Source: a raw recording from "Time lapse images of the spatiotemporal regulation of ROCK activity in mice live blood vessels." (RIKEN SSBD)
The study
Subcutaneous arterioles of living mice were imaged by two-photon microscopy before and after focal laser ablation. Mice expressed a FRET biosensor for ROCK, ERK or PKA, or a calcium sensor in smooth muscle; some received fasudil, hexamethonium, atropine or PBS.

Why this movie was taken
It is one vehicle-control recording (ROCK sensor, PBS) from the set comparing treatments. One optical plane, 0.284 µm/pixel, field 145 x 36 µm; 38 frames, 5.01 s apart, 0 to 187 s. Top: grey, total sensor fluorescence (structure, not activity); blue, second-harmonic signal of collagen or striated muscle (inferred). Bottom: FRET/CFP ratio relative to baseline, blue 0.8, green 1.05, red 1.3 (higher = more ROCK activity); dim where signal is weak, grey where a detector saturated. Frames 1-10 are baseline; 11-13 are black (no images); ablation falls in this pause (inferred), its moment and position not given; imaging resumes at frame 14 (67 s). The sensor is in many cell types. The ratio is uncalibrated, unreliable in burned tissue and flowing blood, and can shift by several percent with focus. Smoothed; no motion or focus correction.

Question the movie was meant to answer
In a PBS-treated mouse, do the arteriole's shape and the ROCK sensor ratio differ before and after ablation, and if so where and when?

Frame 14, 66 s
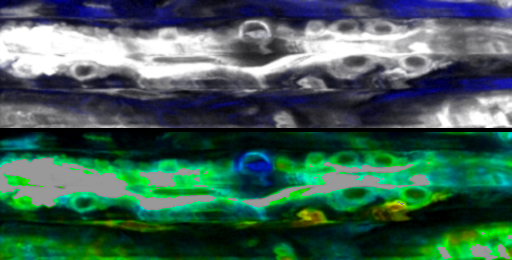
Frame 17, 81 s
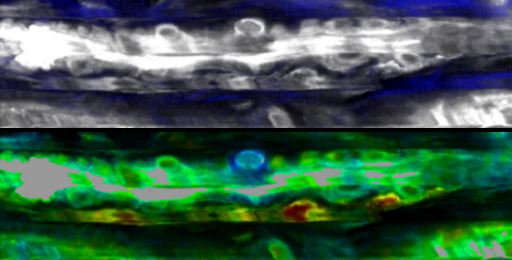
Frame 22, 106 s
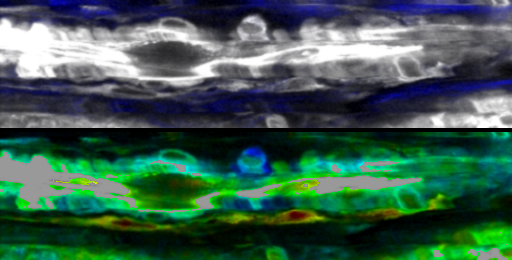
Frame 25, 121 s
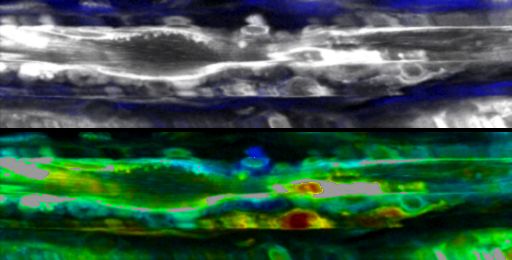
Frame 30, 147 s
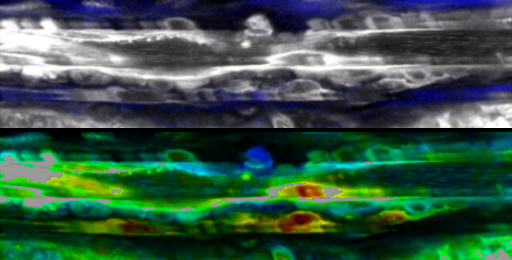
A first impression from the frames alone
Perivascular cells hold a high ROCK ratio while the arteriole constricts and then relaxes. Seen: discrete outer cells reach the highest ratio in view by 71-86 s and remain high to 187 s, across the lumen from the burn and tens of micrometres along it. The nearest cell goes from orange-level to the top of the scale and stays there whether it is domed or flattened, while readable muscle returns to low or intermediate. Some outer patches were already raised at baseline, so part of this is pre-existing. Inference: fibroblasts, macrophages or other adventitial cells may sense injury, released mediators or mechanical unloading, with activation that outlasts muscle tone. The background does not predict a non-muscle cell as the main lasting responder.

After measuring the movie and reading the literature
Sensor rises outside a burned arteriole, cause unproven
After a laser burn to a small mouse artery, three spots just outside the vessel, already somewhat high beforehand, read higher on a Rho-kinase sensor and stay so for two minutes, but similar rises occur in surrounding tissue in other movies and in a mouse given a Rho-kinase inhibitor, so lasting enzyme activation is not shown.

The decisive tests cannot be run or go against the strong claim. There is no ROCK-dead sensor, the main movie has almost no plane-matched frames, and the inhibitor movie shows similar rises.

What is seen: an arteriole burned by a laser clamps down, then relaxes, and three foci outside its muscle, opposite the burn, read high. Recovering the ratio from display hue, all three of three rise. The nearest goes from 1.12-1.19 at baseline to 1.19 when imaging resumes and 1.29 fifteen seconds later, and stays at 1.26-1.30, the display ceiling. The others gain 0.07-0.09 and fluctuate. Foci with the same spacing were already raised at baseline, so these spots did not appear from nothing. Static control tissue is flat, and 0 of 17 extravascular tiles selected on grey alone rise by more than 0.08.

A flattened cell could be diluted by its neighbours before ablation. At matched thickness the nearest focus still reads 1.18 before and 1.29 after. But its grey appearance does not match its baseline image, so another cell or plane remains possible.

In other movies, 11 of 15 spots in four non-fasudil recordings rise by more than 0.05, but only 6 of 15, at least one per movie, also rise by more than 0.03 above their surroundings. In the four spots with at least seven plane-matched frames the rise is 0.04-0.06 and almost wholly shared with nearby tissue, excess 0.002-0.028. In 200617 the rise is tissue-wide, 30 of 43 tiles. One movie, 200707_01, is probably from the same session as the main one and lacks much of the outer tissue at baseline.

Under fasudil, 4 of 6 spots rise by 0.084-0.111, two of them plane-matched in 21 of 23 frames. This corrects my first reading, from two spots, that fasudil lacked the effect. The vessel still constricted, so inhibition is unproven; the result weakens the ROCK reading without excluding it.

Nor is a non-muscle cell the main lasting responder in general: in 200115_4b muscle ends at 1.29-1.30, and here an inner-wall spot also reddens. Readable muscle right of the burn rises to 1.16 and returns to 1.02-1.06, but a nearer segment remains at 1.03-1.13.

Untested are cause, cell type and trigger. The nearest paper opened, PMC11548655, shows calcium-driven ROCK activation in cultured fibroblasts. Left as new is a sensor rise outside a live injured arteriole. I judge the ratio change probably real and lasting ROCK activation in non-muscle cells about one in four. Z-stacks with a ROCK-dead sensor would decide it.

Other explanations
1. Pre-existing high cells shown better after constriction and refocus (about 25% as the main cause in this movie). For: same three foci and spacing at baseline; no plane-matched frames for A or B; in 200707_01 most outer tissue is outside the field at baseline. Against: progressive rise over frames 14-17 and width-matched values.
2. Non-ROCK sensor response or unequal fluorophore damage (another kinase, calcium, pH, heat; about 35%). For: rise in the fasudil movie, tiles +0.058 median, 10 of 32 above +0.08; broad rise in 200617, 30 of 43 tiles, +0.109 median. Against: in the main movie 0 of 17 tiles rise above +0.08, so the change is localised.
3. True ROCK activation (about 25%). For: discrete cells, gradual onset, sensor design. Against: fasudil movie.
4. Autofluorescence or bleed-through (about 10% for the rise; likelier for the baseline offset). For: steady clusters, F1 1.175 to 1.187 under fasudil, Q1 1.26 to 1.29 at the clip. Against: a fixed contaminant should not climb within 15 s.
5. The cells are contractile. Not excluded; no markers.
6. 'Non-muscle cells are the main lasting responder' counts against generality: in 200115_4b muscle right of the burn ends at 1.29-1.30, above the outer cells.

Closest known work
PMC11548655 (opened), nearest: a ROCK FRET sensor in cultured mouse fibroblasts; ionomycin raises the signal through calcium. Same: ROCK signal rising in a plausible cell type. Differs: culture, drug stimulus, no vessel or injury. What would be left as new is a sensor rise in cells outside a live arteriole after injury; its ROCK meaning is untested.
PMC5112504 (opened): two-photon FRET of mouse bladder wall; stretch activates ERK in urothelium, not detrusor muscle. Differs: ERK, bladder, stretch.
PMC4337632 (abstract only): ERK activation spreading in wounded mouse skin.
PMC9338847 (abstract only): mechanical stretch acts on cultured macrophages through RhoA-ROCK/NF-kB.

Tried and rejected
Could the processing have produced it? The movie is a smoothed, clipped, dimmed rendering with unknown smoothing and a per-movie baseline normalisation. Normalisation is fixed per movie, so it cannot create a before/after change; median bright-pixel ratio moves only about 0.99-1.02. Smoothing and single-plane excerpting could reduce the baseline value of a flattened cell; vertical blur and width matching argue against this as the whole cause, but a different optical plane cannot be excluded. Clipping at 1.3 can make a fluctuating value look 'held' for focus B; its plateau is at the clip.
Earlier reading withdrawn: I first took the fasudil movie as lacking the effect, from spots F1 (+0.017) and F2 (+0.027); the other four spots rise by 0.084-0.111.
Spots with no clear rise or no focal excess: P4 +0.043 (excess 0.002), Q1 +0.028 (at clip), T4 +0.029 (-0.001), U1 +0.020; P3 excess 0.010, Q2 0.027, Q4 0.003, T1 -0.056, T3 0.010. Spots were chosen by eye, so counts favour the claim; the grey-selected tiles are the unbiased check. Hexamethonium and the second Fig2E control were not opened (limit of five).

